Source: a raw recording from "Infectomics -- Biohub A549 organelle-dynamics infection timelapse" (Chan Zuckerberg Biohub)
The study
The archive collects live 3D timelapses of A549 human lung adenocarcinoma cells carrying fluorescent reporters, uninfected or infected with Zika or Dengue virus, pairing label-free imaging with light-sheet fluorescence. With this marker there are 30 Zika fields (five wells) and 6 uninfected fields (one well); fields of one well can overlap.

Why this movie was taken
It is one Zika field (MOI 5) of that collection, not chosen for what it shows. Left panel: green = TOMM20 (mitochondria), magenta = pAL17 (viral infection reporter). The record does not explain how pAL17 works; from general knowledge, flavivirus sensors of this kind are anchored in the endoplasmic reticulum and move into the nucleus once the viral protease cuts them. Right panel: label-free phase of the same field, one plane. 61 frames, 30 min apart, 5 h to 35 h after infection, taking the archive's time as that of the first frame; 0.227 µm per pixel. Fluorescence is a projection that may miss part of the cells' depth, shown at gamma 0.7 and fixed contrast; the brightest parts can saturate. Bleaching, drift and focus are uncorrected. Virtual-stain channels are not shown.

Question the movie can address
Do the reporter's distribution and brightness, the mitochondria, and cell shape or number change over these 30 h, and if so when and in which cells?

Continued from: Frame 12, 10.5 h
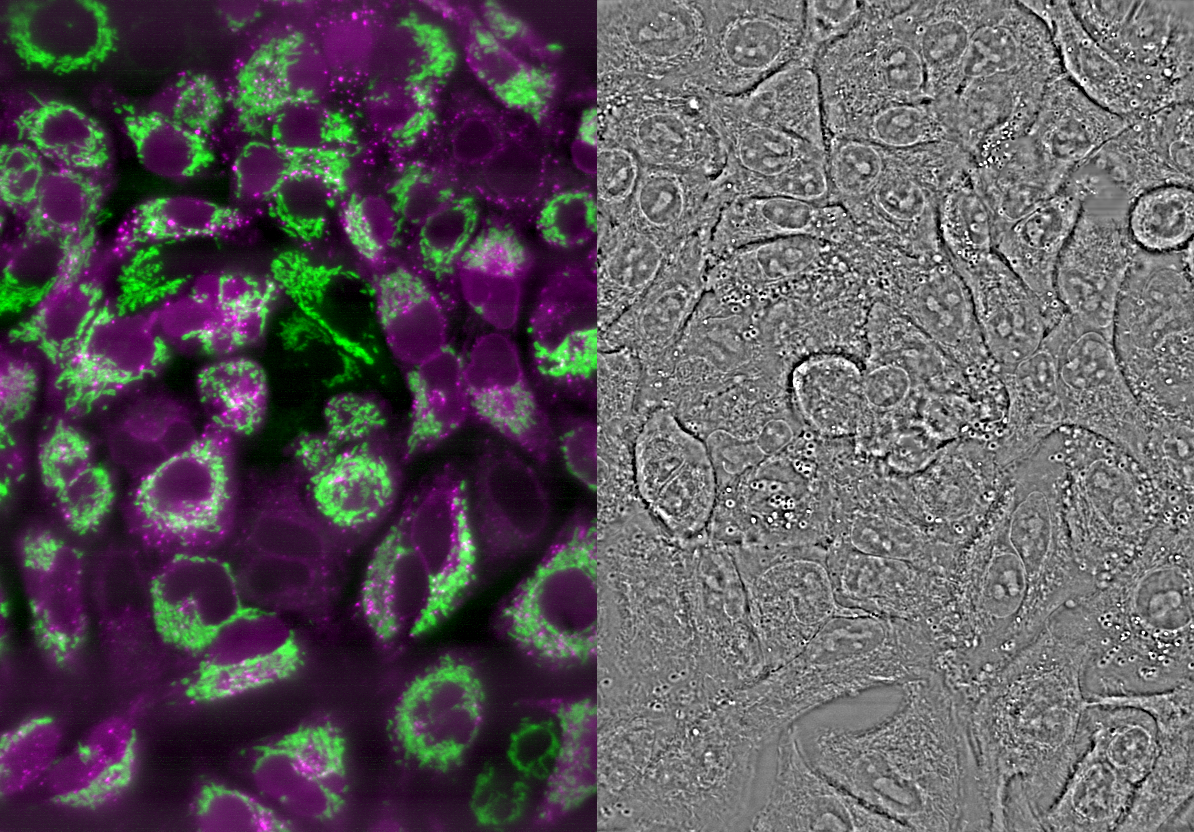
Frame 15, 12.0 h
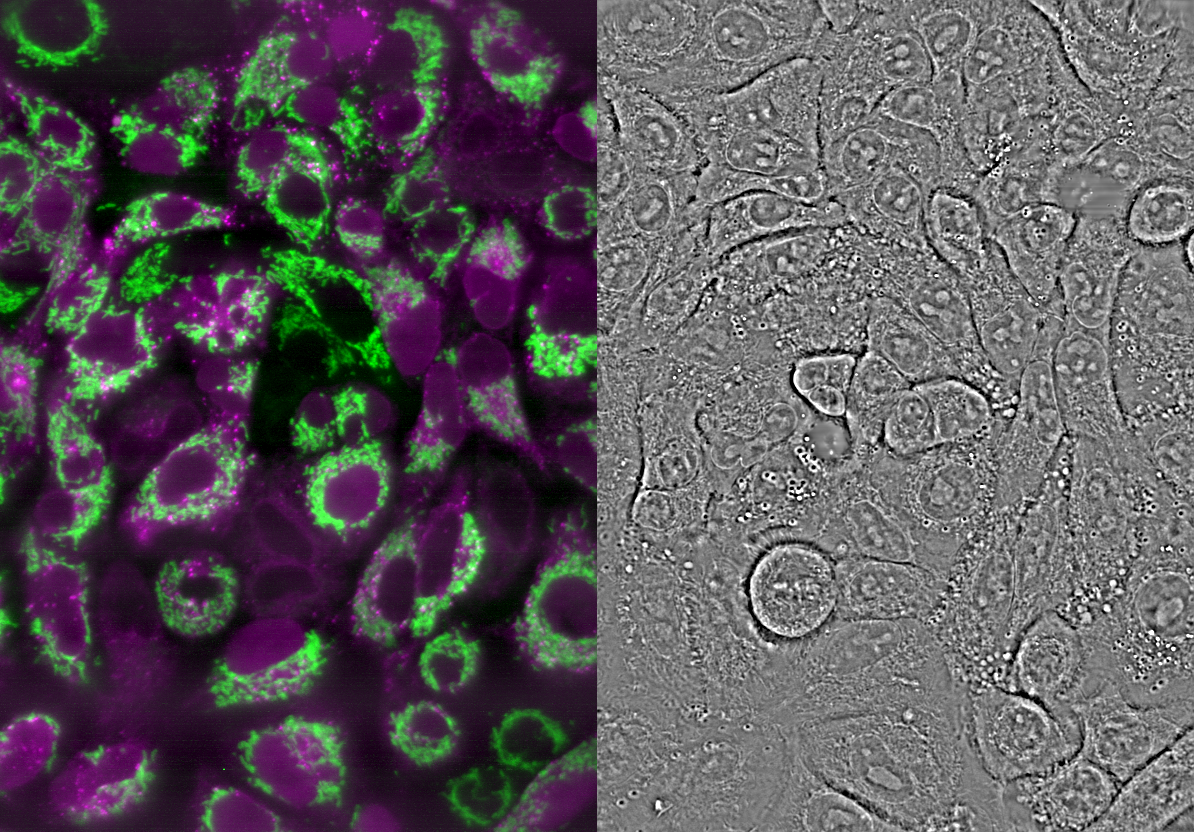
The rounded cell just right of centre was dividing, not dying: by 11.0 h two intact cells with TOMM20-ringed nuclei replaced it, and by 12.0 h they are flattening side by side. Its blebs were therefore probably cortical blebbing during cytokinesis. Its left neighbour also became a small sphere at 11.0 h, but I find no separate sister; by 12.0 h two rounded outlines, probably nuclei, lie under one thick cell border. It may have failed cytokinesis, leaving two nuclei or one two-lobed nucleus.

Lower in the sheet, a flat cell contracted by 11.0 h, became a sphere with mitochondria dispersed throughout at 11.5 h, and is now two daughters with mitochondria gathering around each nucleus. Left of it, another rounded after 11.5 h; a bar excluding both labels is probably its metaphase plate. The cell-free gap near the lower edge has closed as neighbours spread.

Below the blebbing pair, one non-dividing nucleus shows stronger, smoother pAL17. Mitochondria cleared off it by 11.5 h, so unmasking could explain much of this. An upper-left nucleus, already largely clear of mitochondria, creeps up too while the field dims, so cleavage may be starting in a few cells.

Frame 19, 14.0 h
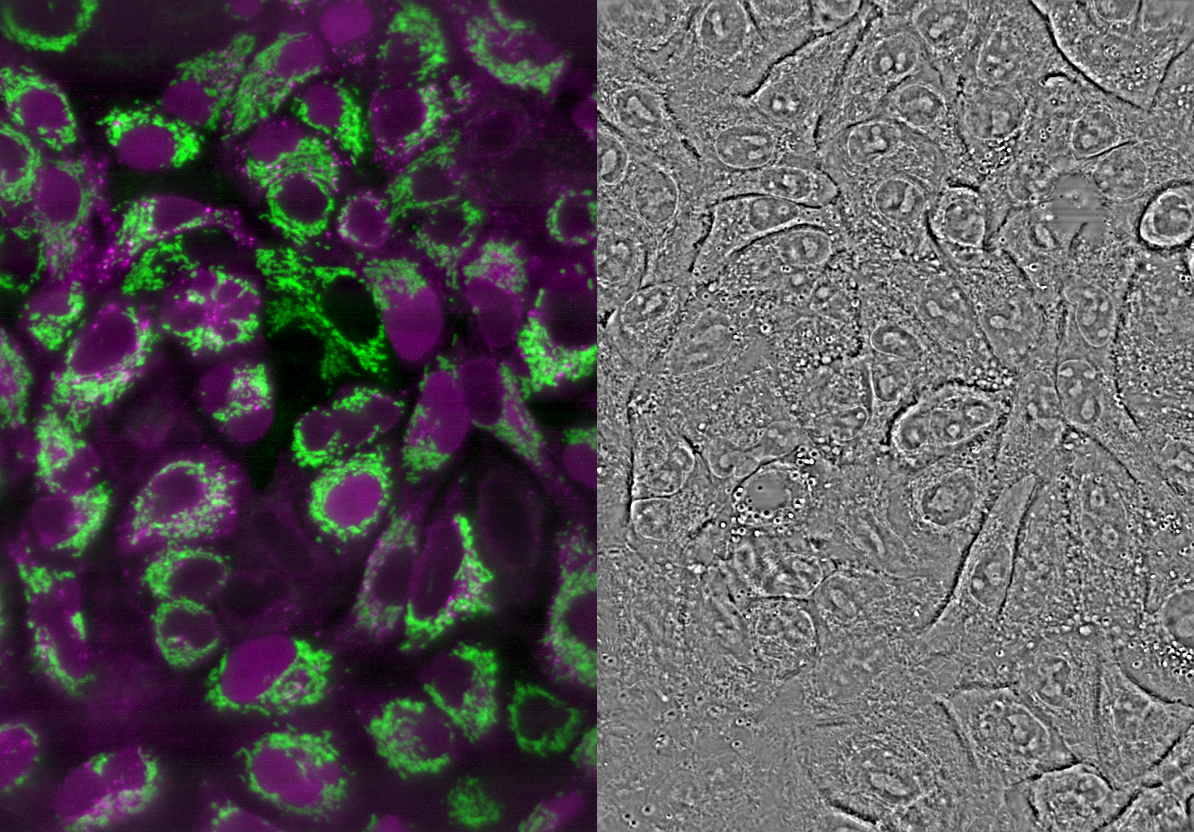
A subset of non-dividing cells is now building up nuclear pAL17, the first pattern here that clearly fits viral protease activity. The nucleus I flagged below the blebbing pair has gained about a quarter in signal since 12.0 h, although the field as a whole dimmed by about a tenth. Mitochondria already ringed it at 12.0 h, so the unmasking I proposed no longer explains the rise well. The upper-left nucleus gains about as much, and others right of centre also rise, whereas the lower cell with mitochondria packed along one side of its nucleus roughly holds its level and several neighbours stay dim. That unevenness argues against a field-wide intensity change, though reporter synthesis or nuclear flattening could contribute. Mitochondria in these cells remain threads and rods, so any cleavage precedes visible mitochondrial damage.

The metaphase cell divided by 12.5 h, and its two dim daughters have flattened. The blebbing pair now shares one thick outline, with mitochondria spread around both nuclei; the daughters may be tightly pressed together or still joined. In their left neighbour, the lobed nucleus now wraps around a cluster of mitochondria.

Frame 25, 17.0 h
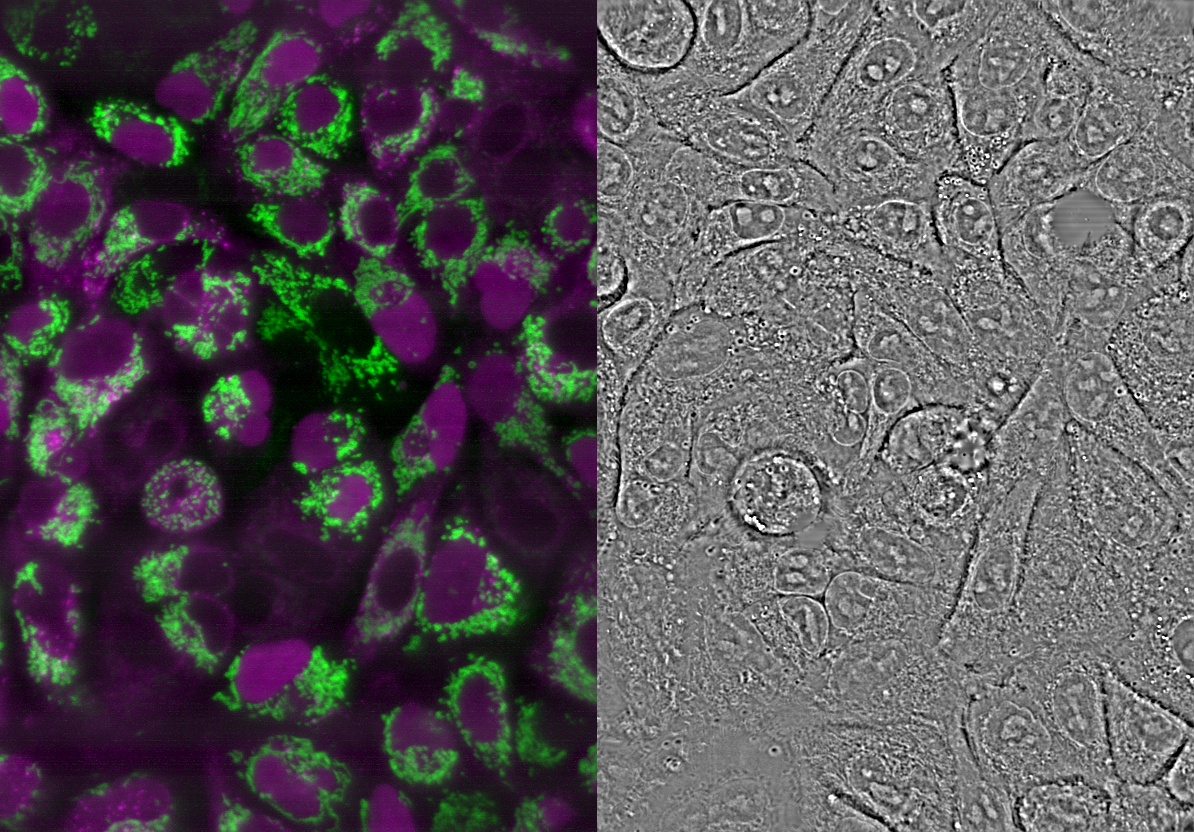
Nuclear pAL17 is rising in more non-dividing cells, which strengthens the case for spreading viral protease activity. New or stronger signals appear in the upper sheet, at the left edge and in the lower-right cell ringed by mitochondria, while neighbours stay dim. In the small cell left of centre, mitochondria condense into a ball in the hollow of its lobed nucleus. In infected A549 cells, viral replication vesicles, ER and mitochondria gather on one side of the nucleus (PMC13288479), so this may be similar remodelling. But the nucleus already looked two-lobed at 12.0 h, just after the cell had rounded, so a faulty mitosis could have shaped it.

One member of the blebbing pair probably died. The two nuclei had separate mitochondrial groups by 14.5 h, which fits two daughters better than one binucleate cell; at 15.5 h one side burst into refractile blebs that then dwindled. The remaining cell keeps a nucleus but has clumped mitochondria. Below it, the strongly reporting cell's mitochondria have become shorter and blobbier, from infection or crowding.

Further left, a flat cell with reporter puncta rounded after 16.5 h, mitochondria dispersed throughout, and a reporter-poor cell in the upper-left corner has rounded too; both are probably entering mitosis.

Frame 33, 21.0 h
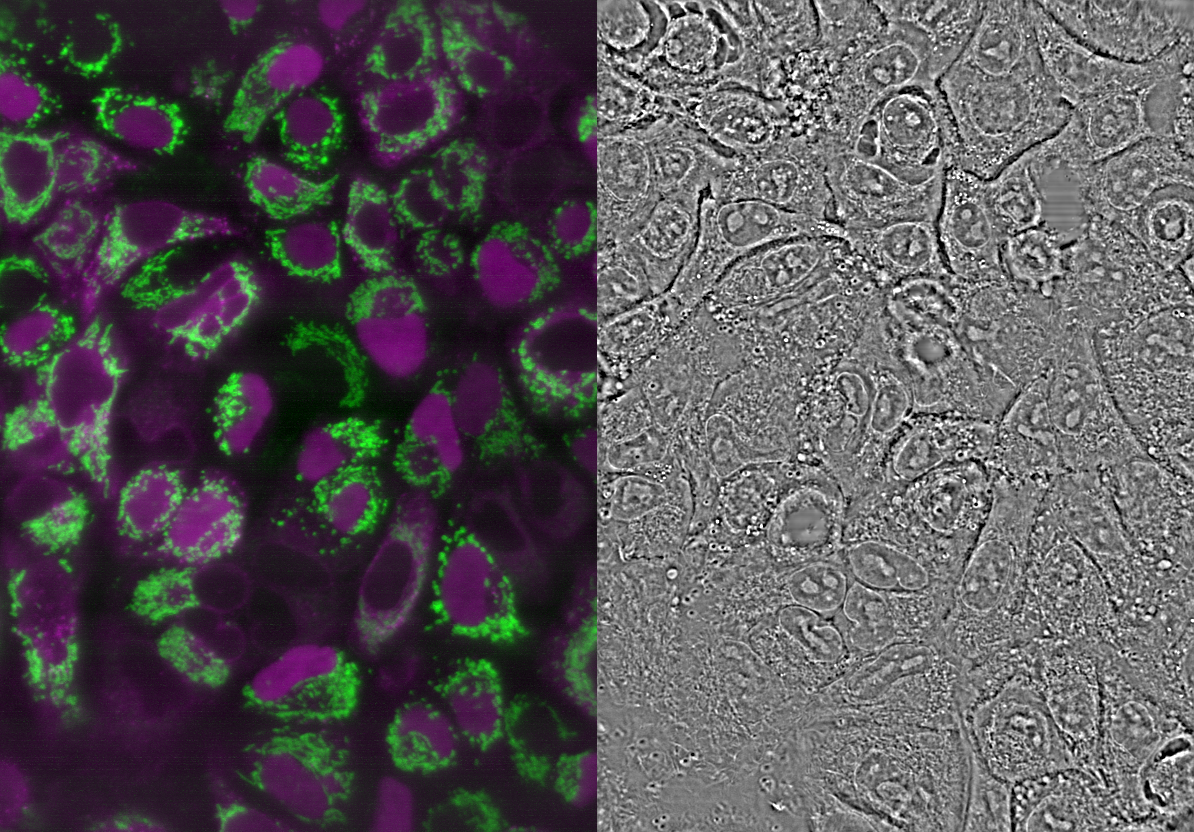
Cell death is becoming a larger part of the response, but it does not follow reporter signal alone. Near the centre, two reporter-poor cells had lain interleaved, one with brighter TOMM20 than the other. Between 19.5 and 20.0 h the brighter one burst into refractile blebs and its mitochondria vanished; the dimmer cell's threads remain as a crescent. This is probably apoptosis-like death, and without reporter its infection cannot be judged. In the upper left, a cell with nuclear pAL17 also gives way to refractile debris by 21.0 h, so probable death includes reporting cells.

Many strong nuclear pAL17 signals persist, and one nucleus in the upper sheet brightens further, while some neighbours stay dim. The lobed nucleus left of centre changes from two lobes to a curved bar as mitochondria spread along its hollow side, consistent with a flexible nucleus pressed by perinuclear contents or linked lobes seen at another angle.

The rounded cell farther left divided by 17.5 h. One daughter's nucleus keeps brightening more than two hours after re-forming, which envelope reassembly alone explains poorly, so a cell can divide and then report. A dim cell near the right side showed a metaphase plate at 18.0 h and two nuclei by 19.0 h, so mitosis continues alongside death.

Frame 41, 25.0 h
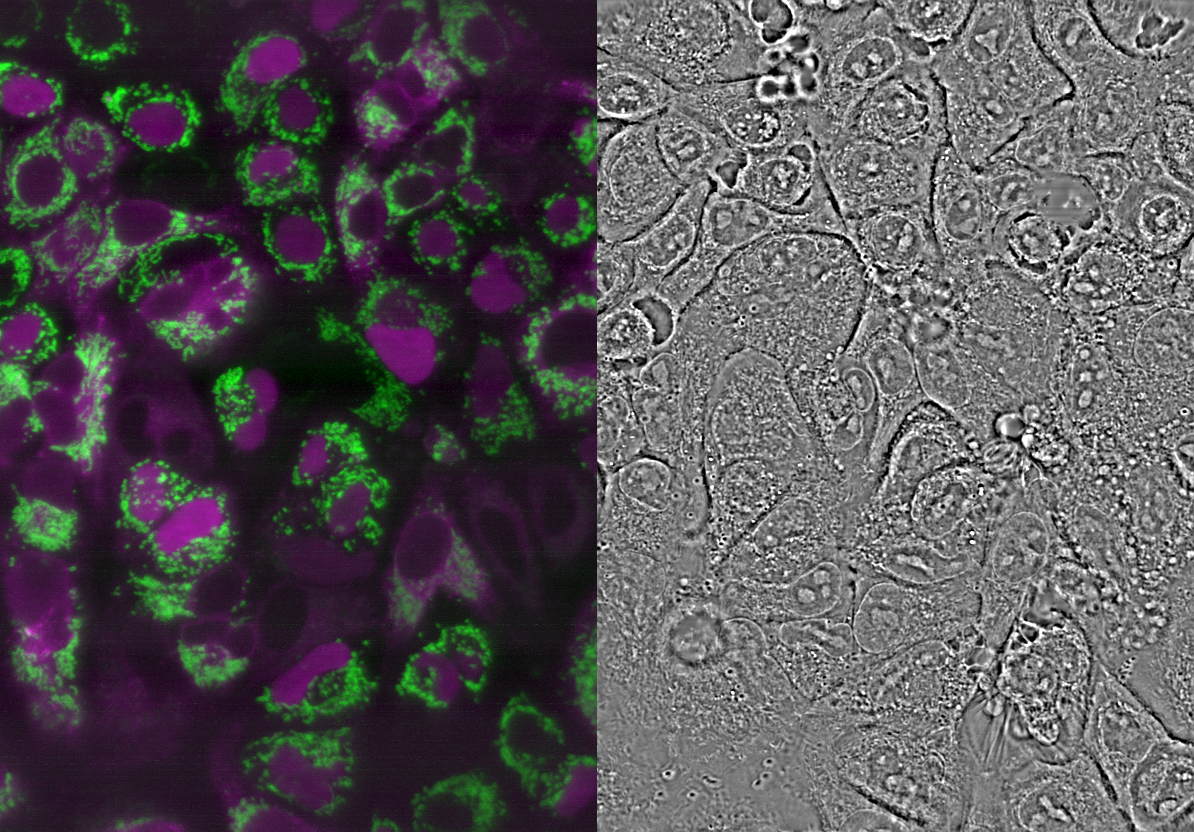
Two more cells with strong nuclear pAL17 have now died, the clearest link yet between presumed protease activity and death, though not proof that one causes the other. The lower-right cell ringed by mitochondria burst into refractile blebs around 23.5 h while its reporter and TOMM20 were still visible; both were gone by 24.5 h. The strong reporter right of centre collapsed between 23.5 and 24.0 h, leaving a small labelled remnant beside blebs. The pattern resembles late apoptosis: long attachment, then rapid collapse. A pair below has contracted, trailing probable retraction fibres, and may be next.

Many bright reporters survive with threads or short rods. Among the brightest nuclei is one daughter of the cell that divided at the lower left by 17.5 h, so a recent mitosis does not exclude strong reporting. The lobed nucleus alternates between lobes and a bar, so either its deformation is reversible or linked lobes turn in view. The central TOMM20 crescent has reorganised into patches of threads, as expected if the dimmer of the two reporter-poor cells outlived its neighbour.

In the upper sheet, a weak reporter probably divided around 23.5 h, so proliferation has not stopped.

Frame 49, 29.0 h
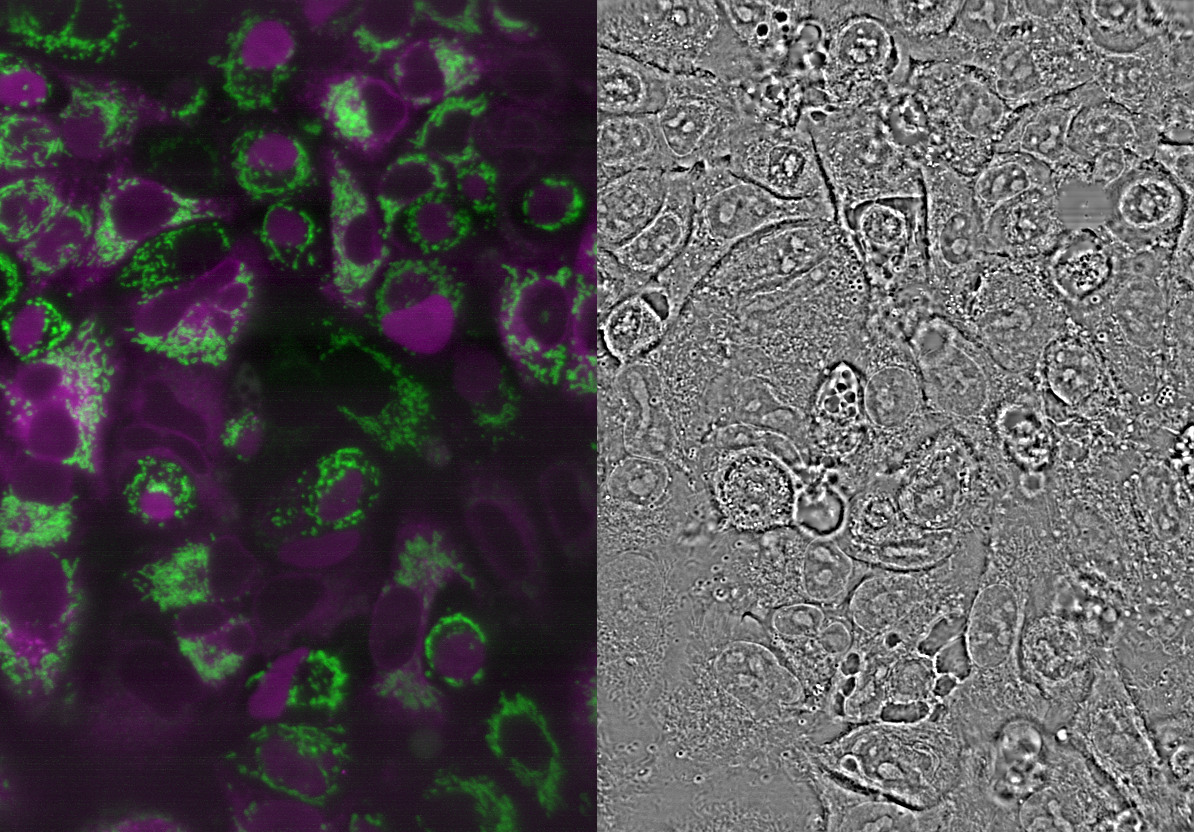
Death now overtakes many of the strong pAL17 reporters, strengthening its association with presumed protease activity without proving cause. The strong reporter near the right side was replaced by refractile blebs by 26.5 h. Of the contracted lower-right pair, one member probably died as blebs appeared, while the other survives with ring-shaped mitochondria. The last of the blebbing pair shrank into a dim remnant by 26.5 h. At the lower left, the brighter of the two sisters from the 17.5 h division collapsed between 27.0 and 27.5 h; the other has rounded, with a smaller reporter spot. In the upper left, a nucleus that had reported since about 14 h shrank with its mitochondria after 27.5 h and was nearly gone by 28.5 h.

The cell with the lobed nucleus kept its nucleus and mitochondria until 28.5 h, then within half an hour became a dim, vacuole-filled remnant. Its deformation was tolerated for hours, so collapse is a late, fast step, perhaps when membranes rupture.

Several strong reporters survive, as do weaker ones with threadlike mitochondria, perhaps at an earlier stage or uninfected. The central reporter-poor survivor keeps its threads. A right-edge cell became a sphere with dispersed mitochondria at 26.0 h, then re-flattened as two daughters by 27.5 h.

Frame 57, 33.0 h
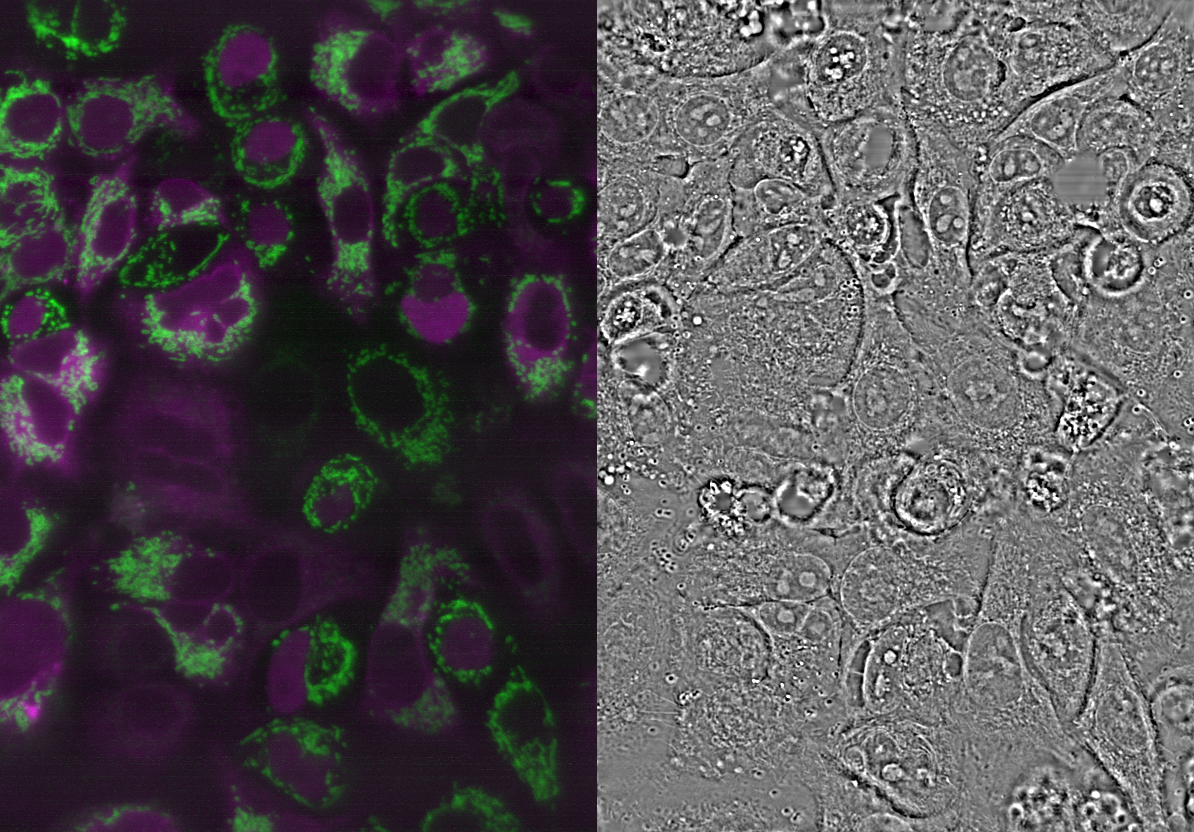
Division and death now run side by side. In the upper left, a weakly reporting cell pinched into a two-lobed shape by 30.5 h and became two cells by 31.0 h. The left-edge cell, flat with a clear nucleus at 30.5 h, rounded by 31.0 h as pAL17 and mitochondria spread through it; its daughters re-formed nuclei by 32.5 h. At the lower left, a dim reporter was a sphere with a probable metaphase plate at 32.5 h, and two faint nuclei now lie there.

Meanwhile the rounded lower-left survivor collapsed into blebs after 31.0 h, completing the loss of both sisters of that reporting pair. Right of centre, a cell with only weak nuclear pAL17 also burst after 30.5 h, so a strong signal is not required for death.

The central TOMM20 patches now ring a reporter-poor nucleus, so that cell has outlived both its reporter-poor neighbour and several strong reporters nearby. Several strong reporters survive, perhaps because infection or tolerance differs between cells.

